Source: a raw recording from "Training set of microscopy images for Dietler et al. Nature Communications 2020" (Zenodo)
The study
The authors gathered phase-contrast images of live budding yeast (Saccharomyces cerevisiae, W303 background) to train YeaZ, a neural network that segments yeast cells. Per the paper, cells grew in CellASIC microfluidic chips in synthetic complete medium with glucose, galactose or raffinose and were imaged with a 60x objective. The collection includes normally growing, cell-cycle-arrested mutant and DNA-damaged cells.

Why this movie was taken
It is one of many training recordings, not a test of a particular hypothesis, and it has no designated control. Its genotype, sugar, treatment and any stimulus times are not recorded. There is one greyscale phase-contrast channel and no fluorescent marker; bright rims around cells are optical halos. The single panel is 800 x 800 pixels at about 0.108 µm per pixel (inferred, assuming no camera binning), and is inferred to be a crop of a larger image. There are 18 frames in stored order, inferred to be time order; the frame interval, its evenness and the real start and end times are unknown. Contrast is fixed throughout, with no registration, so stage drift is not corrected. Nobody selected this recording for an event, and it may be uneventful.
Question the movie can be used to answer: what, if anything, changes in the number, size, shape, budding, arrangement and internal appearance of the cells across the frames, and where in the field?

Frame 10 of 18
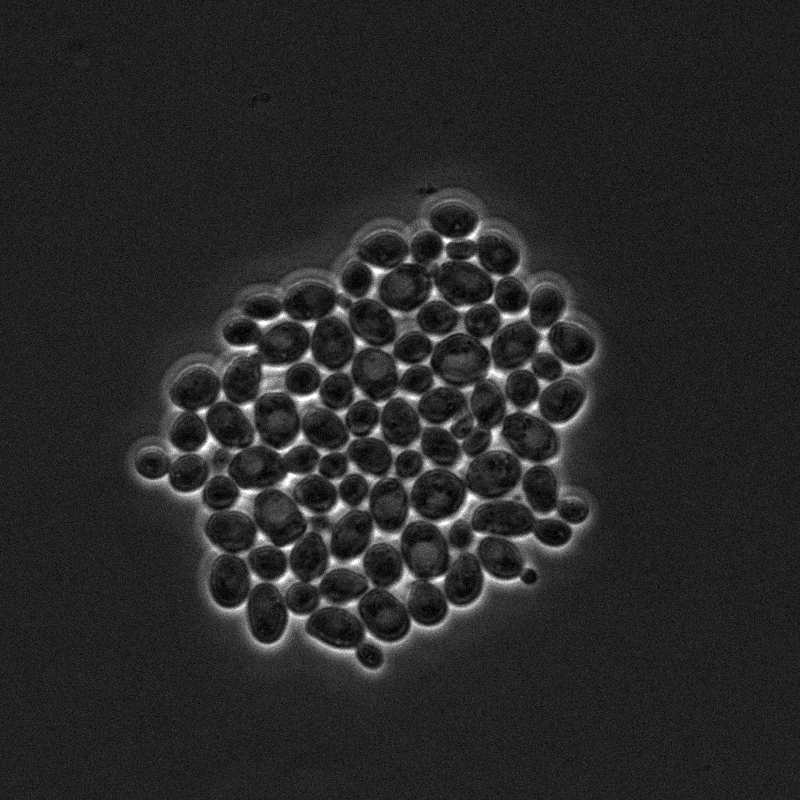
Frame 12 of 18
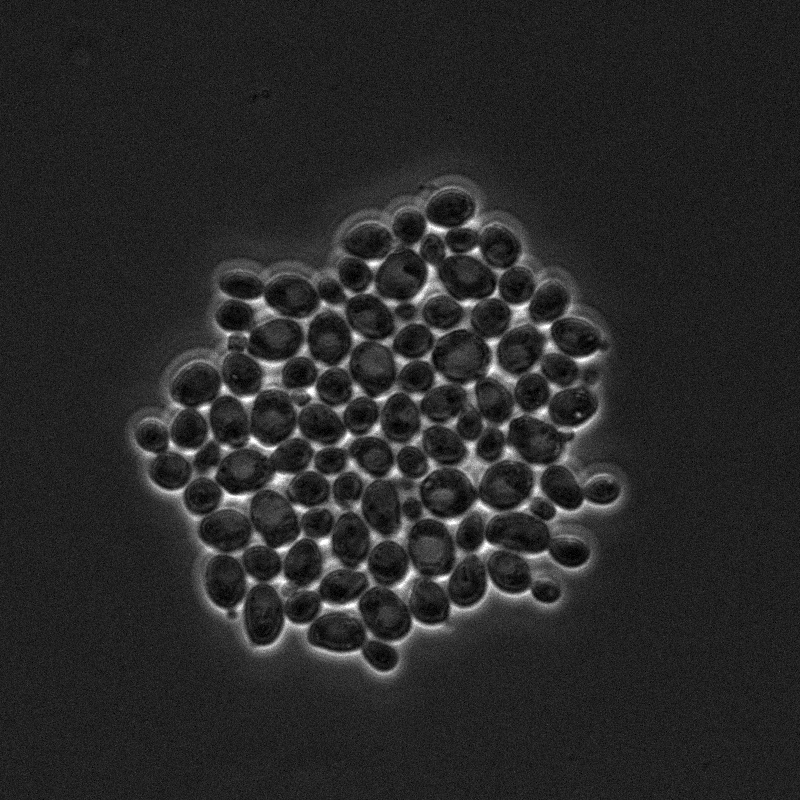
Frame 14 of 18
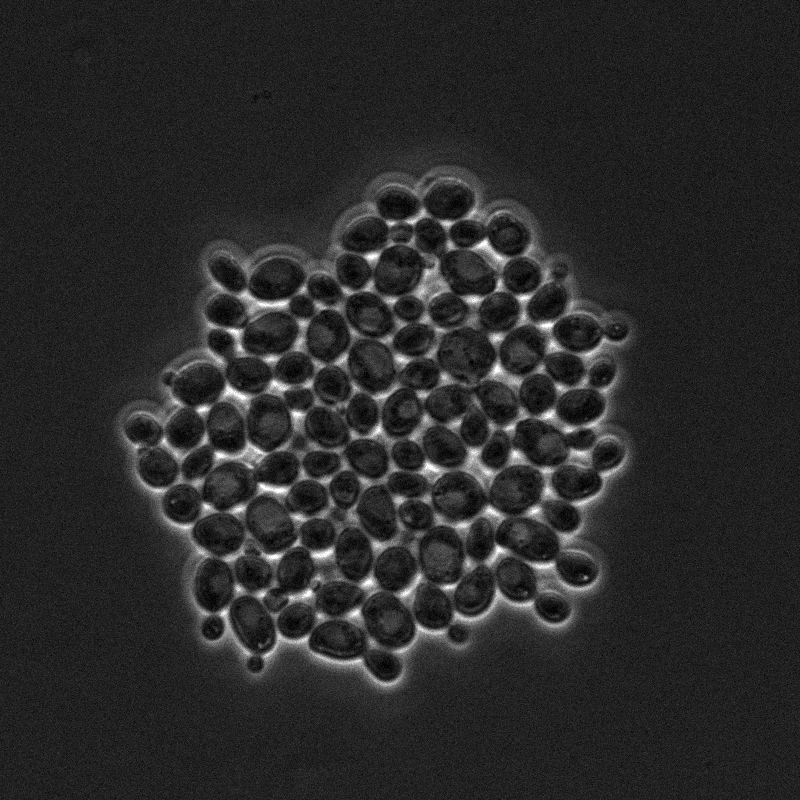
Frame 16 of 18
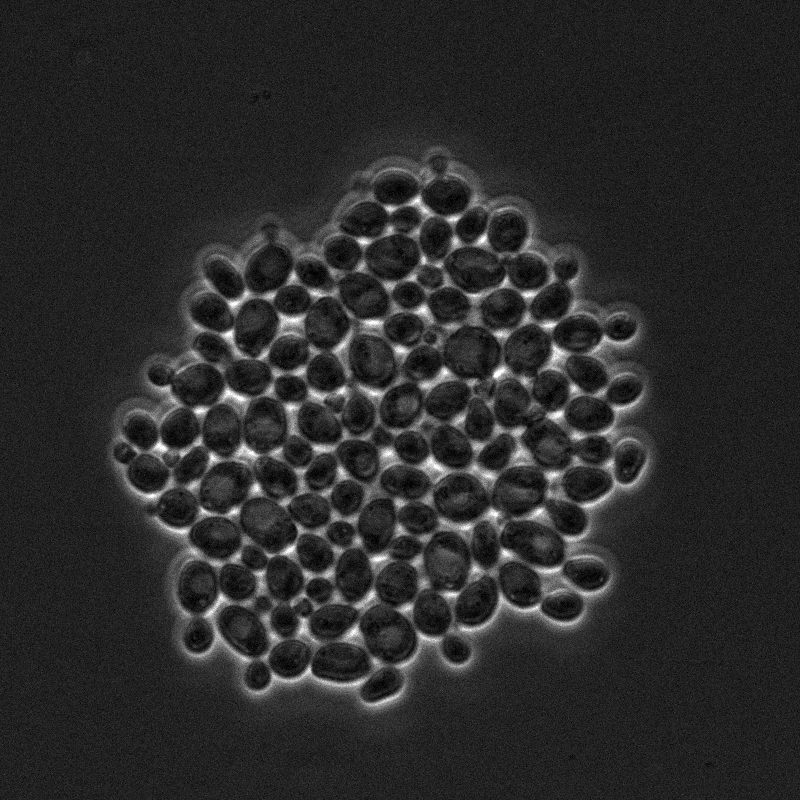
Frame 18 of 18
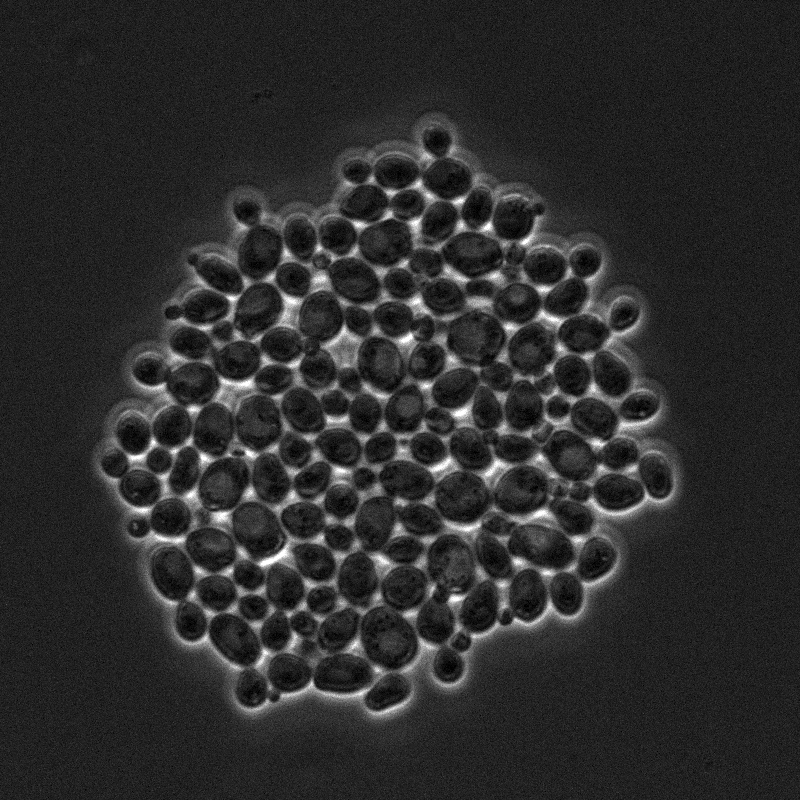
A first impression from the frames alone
Daughter pivots in the same frame that her mother rebuds. Seen: the bud first visible in frame 8 swings from lying flat in frame 16 to nearly upright at the mother's flank in frame 17, when a new point appears on the mother. Established: a mother normally rebuds only after the previous mitosis, and septum digestion loosens the pair. Inference: separation may release a stiff neck into a hinge, so a pivot could serve as a label-free sign of division. One mother cannot show that the timing is more than coincidence.

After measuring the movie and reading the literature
Daughter yeast cell swivels as mother buds again
At the edge of a yeast colony one daughter cell swings about 55-75 degrees in the same frame that its mother starts a new bud; all six older pairs that could be followed also lost their fixed angle, but only this one did so in the very frame of a visible new bud.

The decisive tests, a neck marker and a separation mutant, could not be run, and the claim of exact coincidence failed the test that could be run: one of six pairs.

What is seen: a daughter cell at the lower-right rim swings hard in the frame where her mother shows a new point. Her long axis is steady at 7-17 degrees in frames 12-15, slips to -5 in frame 16 and moves a further 55-74 degrees in frame 17, depending on the outlining method. It is the largest of 654 measured steps and the background does not drift. Rotation begins a frame before the new point appears, the mother turns the other way, and the new bud does not touch the daughter.

I then asked whether pairs keep a fixed angle and later lose it. All six pairs that could be followed at least eight frames after bud appearance lost their earlier angle. Steps of 18 degrees or more were 7 of 44 in older buds and 1 of 27 in younger ones (after dropping one wrongly assigned pair). Pairs B and C are clearest: near zero for five or six frames, then past 50 degrees. But the picture is not clean. The target was already 21-24 degrees off the line, E drifts gradually, F wavers beforehand, and four pairs about six frames old had shown no such step when the movie ended. The cuts were chosen after looking.

Timing against rebudding varies. The target is simultaneous; C and E show the next bud one or two frames later; B shows none by the end; for F and G the owner of the nearby bud is unclear. Rough succession late in the cycle is plausible; a same-frame rule is not.

The likeliest cause, inferred only, is that the neck loosens after cytokinesis and rim forces roll the daughter. The main rival is outside force alone: the neighbouring daughter turns the same way in the same frames, and two apparently attached pairs rotate strongly. The neck path brightens too, but rotation alone could do that. One focal plane shows only a projection, so tilt may contribute; an uneven frame interval is not excluded.

The YeaZ paper does not discuss this in the passages read. The nearest paper, BABY, notes buds pivoting with flow and times cytokinesis from bud growth. What is left as new is a small measurement idea: a lost neck angle as a sign of separation. It rests on six pairs in one movie of unknown strain and frame interval.

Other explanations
Flow or crowding turns the pair without separation (0.30 for A). For: neighbour daughter G turns the same way over f16-18, by about -59 to -75 deg; two attached-looking pairs rotate strongly, F's mother -52 deg at f12-13 and pair E's line by about 49 deg f10-12 with only 14 deg misalignment change; BABY reports buds pivoting with flow. Against: in A mother and daughter counter-rotate. External force is likely the motor in either case.

Exact same-frame timing is chance (0.7, a judgement): 1 of 6 pairs.

New bud pushes the daughter (0.03): it emerges elsewhere and does not touch her.

Imaging or analysis artefact (0.02): thresholds agree, drift nil. A single focal plane shows a projection, so out-of-plane tumbling may add to the angle and to the f16 narrowing (0.72 to 0.59). No averaging was used. An uneven frame interval could exaggerate the step; whole-field difference (15.5, 16.3, 17.5) and object count (113, 121, 133) rise smoothly in f16-18, which gives no sign of a gap but does not rule it out. The crop does not cut these cells.

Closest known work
PMC10371227 (BABY, opened): nearest. Same: label-free yeast movies; says buds often pivot around their mother with medium flow; predicts cytokinesis from a peak in bud growth rate, checked with Myo1-GFP; notes neck darkening. Differs: pivoting is a tracking problem, not a sign of separation, in the passages read. Left as new: only the idea that a lost fixed neck angle could time separation.

PMC8973578 (DYLC chip, opened): flow rotates attached buds; daughters removed after cytokinesis. No neck-angle readout.

PMC10468069 (TORC1/Cbk1, opened): rebudded cells still carrying Cts1-GFP at the division site in a cdc15-2 experiment. No pivot measure in the passages.

PMC6181423 (Amn1/Ace2, opened): septum hydrolysis and separation; no pivot in the passages.

PMC5697893 (colony model, opened): models daughters only after detachment.

Abstracts only: PMC3582507 (Gps1; haploid bud site beside the division site after separation) and PMC8579017 (impedance detection of daughter dissection).

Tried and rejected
Same-frame pivot and rebud as a rule: rejected, 1 of 6 pairs.
Raw axis swing as a division mark: rejected, since pairs F and E rotate largely as bodies while apparently joined.
Pivot always being abrupt: rejected, E is gradual; F was unsteady beforehand.
Neck-path brightness as independent proof: rejected, coupled to rotation.
Early round buds: not interpretable. Pair 'F2' in a check has a wrong mother and is dropped. Pair D dropped (mother lost in f5 and f16-18); pairs N, O and K have too few usable frames. K's 81 deg step is a tiny bud but is reported. I measures -47 at f14, tiny. J changes by 16 deg at f18, below the cut.
Tracking failures: G f17 and B f18 re-measured by thresholding; F joined from three track fragments. The 18 deg cut and age 6 cut were chosen after seeing the curves, so no significance is claimed.

